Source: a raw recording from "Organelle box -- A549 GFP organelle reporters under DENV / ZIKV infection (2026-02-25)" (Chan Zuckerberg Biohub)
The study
Live A549 human lung adenocarcinoma cells, each well carrying one GFP-tagged organelle marker (EDC4, MAP1LC3B, NCLN, ATP1B3 or GOLGA2), were imaged in 3D every 6 h on a spinning-disk confocal in two uninfected wells, a Dengue-virus well and a Zika-virus well.

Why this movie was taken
It is one of 9 fields of the Zika well D4 with the ATP1B3 marker, part of a collection comparing organelles with and without infection; it was not chosen for what it shows. Left panel: GFP-tagged ATP1B3, a plasma membrane marker, as the archive's maximum projection, which may not span the full cell depth; gamma 0.7, fixed contrast, brightest parts can saturate. Right panel: the same field in label-free phase, reconstructed from brightfield, one plane. 0.352 µm per pixel. Only 4 frames, at 0, 6, 12 and 18 h after the first; filming began a few hours after virus was added (exact delay and dose not given). No channel reports which cells are infected. Cells can move, divide or detach unseen between frames. No correction for bleaching, drift or focus was added.

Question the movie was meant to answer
In a Zika-exposed well, do the distribution and brightness of ATP1B3-GFP, and the shape and number of cells, change over 18 h, and how does this compare with uninfected and Dengue wells?

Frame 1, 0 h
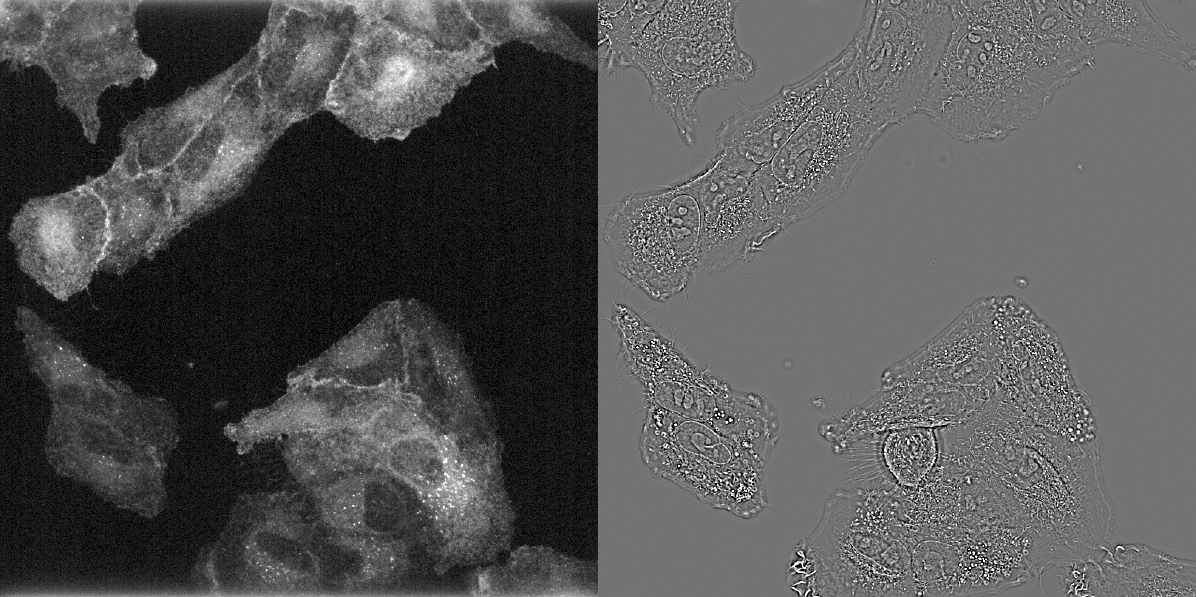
These A549 lung epithelial cells depend on the Na⁺/K⁺-ATPase, whose β3 subunit, ATP1B3, carries the GFP. From other work, β subunits help the catalytic α subunit fold and leave the ER; the assembled pump then exports three Na⁺ for every two K⁺ imported, sustaining membrane potential and cell volume. Zika virus is translated and replicates on ER membranes and buds into the ER, so infection could disturb delivery, recycling or turnover of this surface protein before it damages the cell.

At this first time point the cells are mostly spread and adherent, in islands separated by bare substrate. ATP1B3 outlines contacts between neighbours, where two membranes meet and stand partly edge-on, and covers the cell surfaces more diffusely. Nuclei exclude it. Brighter haze beside some nuclei probably combines pump in the secretory pathway with overlying membrane, while puncta, dense in one cell of the lower island, are probably endosomes or lysosomes. Expression differs from cell to cell.

One cell in the lower island has rounded up, with fine retraction fibres beside it; it could be entering mitosis or detaching. Granular cytoplasm is widespread, but nothing here identifies infected cells, and this frame already follows several hours of exposure.

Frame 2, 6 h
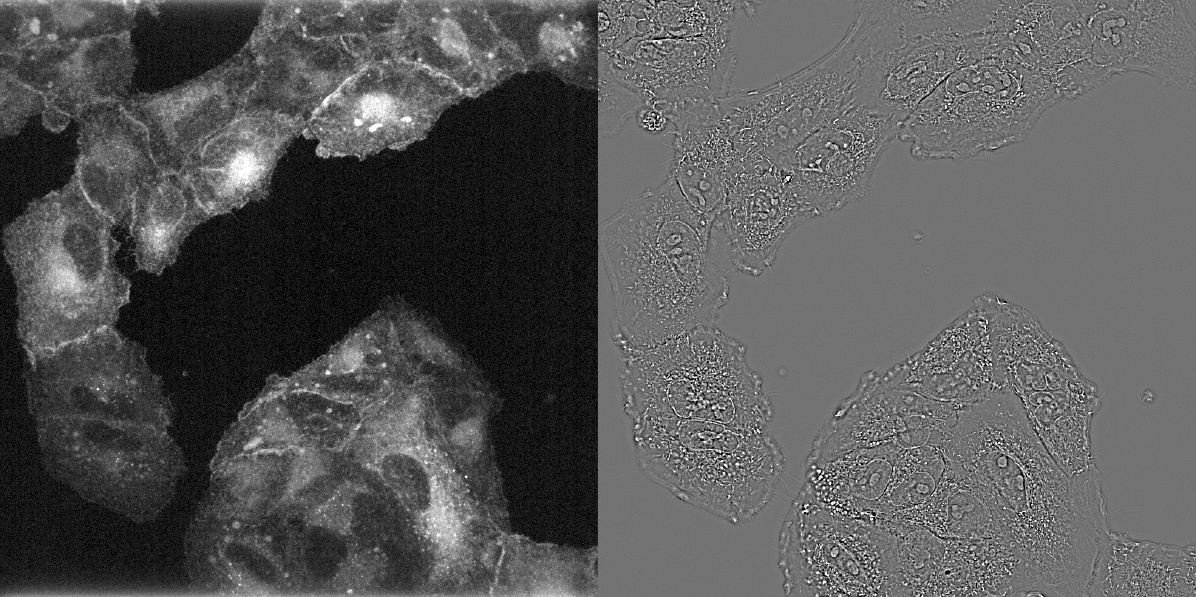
The epithelial cells are still migrating and remaking contacts, so exposure has not stopped motility or adhesion by this point. The upper strand has bent and reached the formerly separate lower-left cells at one end and the upper-left group along its flank. ATP1B3 already lines both new borders, showing that the pump accumulates where membranes meet. Elsewhere in the strand a small gap is spanned by fine processes, perhaps retraction fibres.

Several upper-strand cells now hold intense ATP1B3 beside the nucleus. One edge cell has large bright bodies, and smaller rounded bodies of a few square micrometres appear in upper-left, upper-right and lower-island cells, yet junctional signal persists. This could be pump held in the Golgi or recycling endosomes, or swollen endolysosomes; in a projection, thicker, more compact cells would also look brighter. Zika-disturbed ER traffic is possible but unresolved by this marker.

The rounded cell in the lower island is gone. Two neighbouring nuclei near its site fit completed division and respreading, though detachment went unobserved too. A small granular, rounded body sits at the edge of the upper-left group. Overall, cells remain spread, without widespread loss.

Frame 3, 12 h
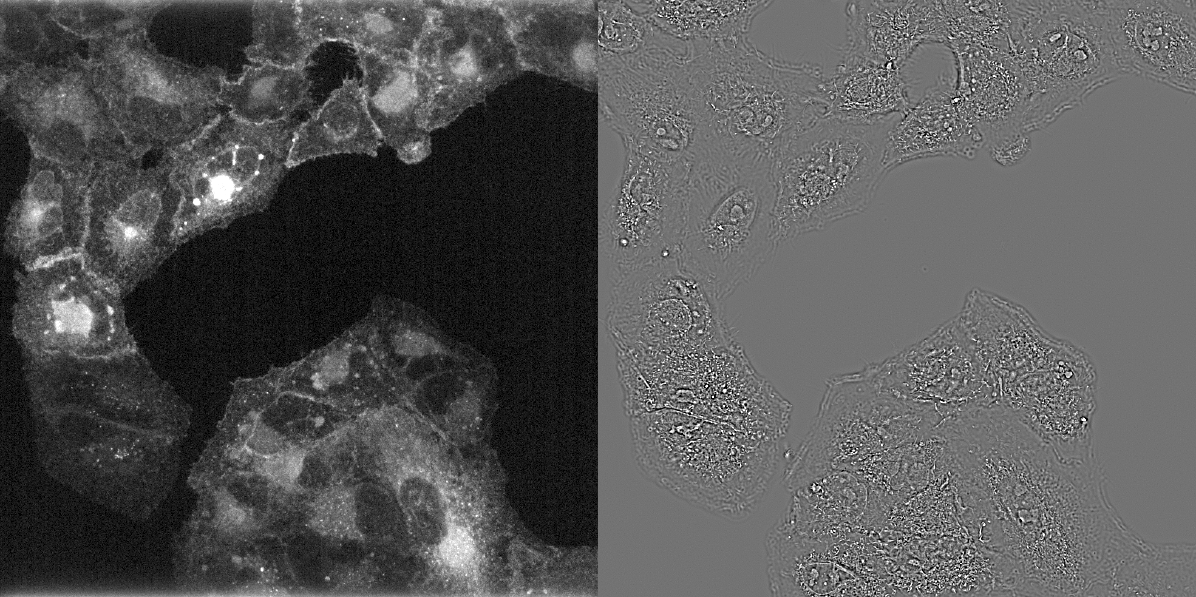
In a subset of cells, ATP1B3 has condensed from haze into dense masses beside the nucleus. In the middle of the strand, the cell with the most intense haze at 6 h, recognisable by its infolded nucleus, carries a saturated mass of roughly 70 to 100 µm², with bright bodies along its labelled nuclear rim. The cell above the dim lower-left pair is more compact and holds a large angular mass ringed by smaller bodies; the formerly punctate lower-island cell also has a dense mass. Because the nuclear envelope is continuous with the ER, the rim makes ER-held pump likelier than the Golgi or endolysosomes suggested earlier, without excluding them.

In HeLa cells, Zika gathers ER clusters from several sites into perinuclear replication compartments of 50 to 300 µm² (PMC10754076), which could trap newly made subunits. Overexpressed ER proteins can also stack ER without virus (PMC2737311), but three uninfected fields filmed alike show only softer perinuclear haze, while a second field of this well has a similar ringed mass by 6 h. That favours, without proving, a link to exposure.

Both strand cells keep ATP1B3 at their borders, so the surface pool is not lost. Neighbours have largely closed the earlier strand gap, while a larger hole edged by retraction fibres has opened farther along the strand. A small rounded body sits at the strand's edge, but most cells remain spread.

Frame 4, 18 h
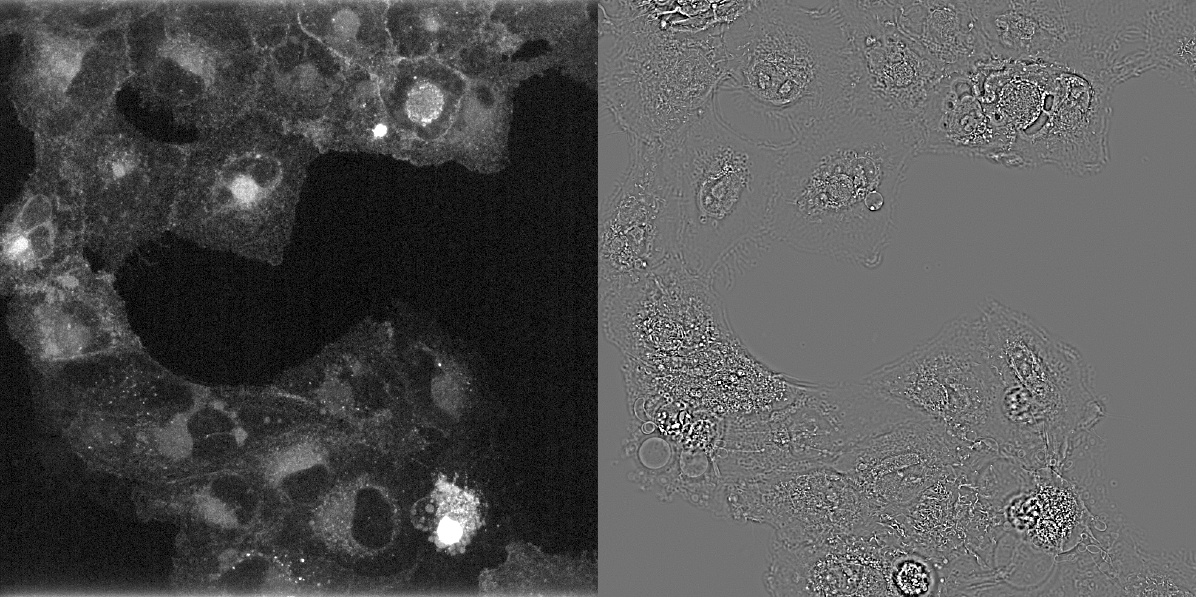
Some cells in this field are now dying while most stay spread and joined. The lower-island cell that held a dense mass has probably shrunk into an intensely ATP1B3-bright, blebbed body, since its nucleus is gone from that site. Granular remains with clear blisters lie where the lower of the dim lower-left pair had been, so that cell has probably died too; two more granular or rounded bodies sit on the island. Such ballooning fits membrane failure late in death. Three uninfected fields show no comparable bodies at this time, but infection of these cells is not shown. In other work wild-type A549 cultures survived low-dose Zika for six days, while RIG-I-deficient ones died (PMC7349056), so early death may depend on dose and innate response.

Living cells have closed the space between island and lower-left group. In the upper-right strand a round ATP1B3-bright body sits in a darker surround, beside large clear outlines.

Internal ATP1B3 has diverged. The middle-strand cell has lost most satellite bodies, as expected if ER clusters merge centrally, but its mass is also at least a quarter dimmer at its peak; the angular mass below has given way to haze, while a left-edge cell has brightened. Remodelling or clearance fits better than steady trapping.

Borders in the middle strand have faded, and total field signal fell by about a sixth. Uninfected fields held steady or gained, so bleaching alone is an unlikely cause; flattening, focus or reduced surface delivery remain.

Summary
A549 cells use the Na⁺/K⁺-ATPase to maintain ion gradients and volume. The GFP-tagged β3 subunit reports both surface membrane and subunits moving through the cell. At 0 h, ATP1B3 marked borders and cell surfaces, with puncta dense in one cell of the lower island. By 6 h, the upper strand had joined the lower-left cells and the upper-left group through labelled borders, while several cells gained bright signal beside the nucleus or rounded bright bodies. By 12 h, some carried compact masses, two of them ringed by smaller bodies, yet borders persisted. A labelled nuclear rim made ER retention plausible, and the arrangement resembles the ER clusters that Zika gathers beside the nucleus in HeLa cells (PMC10754076), but Golgi and endolysosomes remain possible. By 18 h, two prominent masses had dimmed or dispersed while another cell brightened, so internal pools were changing rather than simply accumulating. Some middle-strand borders had faded. A blebbed, brightly labelled cell and three other rounded or granular bodies indicated death, while living cells joined the two groups. Motility and adhesion therefore persisted alongside local death.

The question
The movie answers partly. ATP1B3 distribution changed: perinuclear signal rose in a subset of cells at 6 and 12 h, then diverged at 18 h, when some borders were fainter. Total field signal rose at 6 h, then ended about a tenth below its start.

Compared fields point to a difference from uninfected cells. In three uninfected fields from two wells, total signal rose by roughly 20 to 45% over 18 h, cell cover grew from about 57–61% to 79–89% of the field, and perinuclear signal stayed a soft haze without ringed masses. Here cover grew only from about 53 to 67%. A second field of the Zika well kept nearly constant signal, grew from 55 to 73% cover, and also showed ringed masses and dying bodies. One Dengue field had dense unringed masses at 12 h, blebbed bodies and a late fall in signal, but started more crowded. Cover is underestimated where cells are very dim. These are few fields, with one Zika and one Dengue well, so well-to-well differences are not excluded. Net cell number is unresolved because cells cross the field edges, overlap and may divide or detach between frames. Infection cannot be assigned to any cell, so the differences are consistent with a virus effect but do not prove one.

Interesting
1. The bright dying cell at 18 h lies where a punctate cell at 0 h became brighter at 6 h and held a mass at 12 h. Overloaded secretory or degradative traffic may precede death, but the dimmer dying bodies show that high ATP1B3 is not required. Confidence in the lineage is moderate, in causation low. Track cells every 10 minutes with a viability dye, then stain viral envelope protein.

2. Perinuclear masses ringed by smaller bodies appear in both Zika fields examined and none of three uninfected ones, and they can shrink or disperse within 6 h. In A549 cells, Zika replication vesicles cluster on one side of the nucleus in an aggresome-like site with modified ER (PMC13288479); pump subunits held there would give this pattern. Delayed ER export, autophagy or recycling could too. Confidence in the change is fairly high, in its compartment low. Co-image ER, Golgi and LAMP1, add surface labelling and double-stranded RNA staining, and block lysosomal degradation.

3. In the upper-right strand at 18 h, a round ATP1B3-bright body about 13 µm across sits inside a darker surround, with large clear, vacuole-like outlines nearby in phase. This could be cell-in-cell engulfment, an overlying rounded cell, or vacuolation, which Zika causes in human myoblasts (PMC7508361). Confidence is low. Inspect the original z-stack, then use membrane and ER dyes with viral staining.

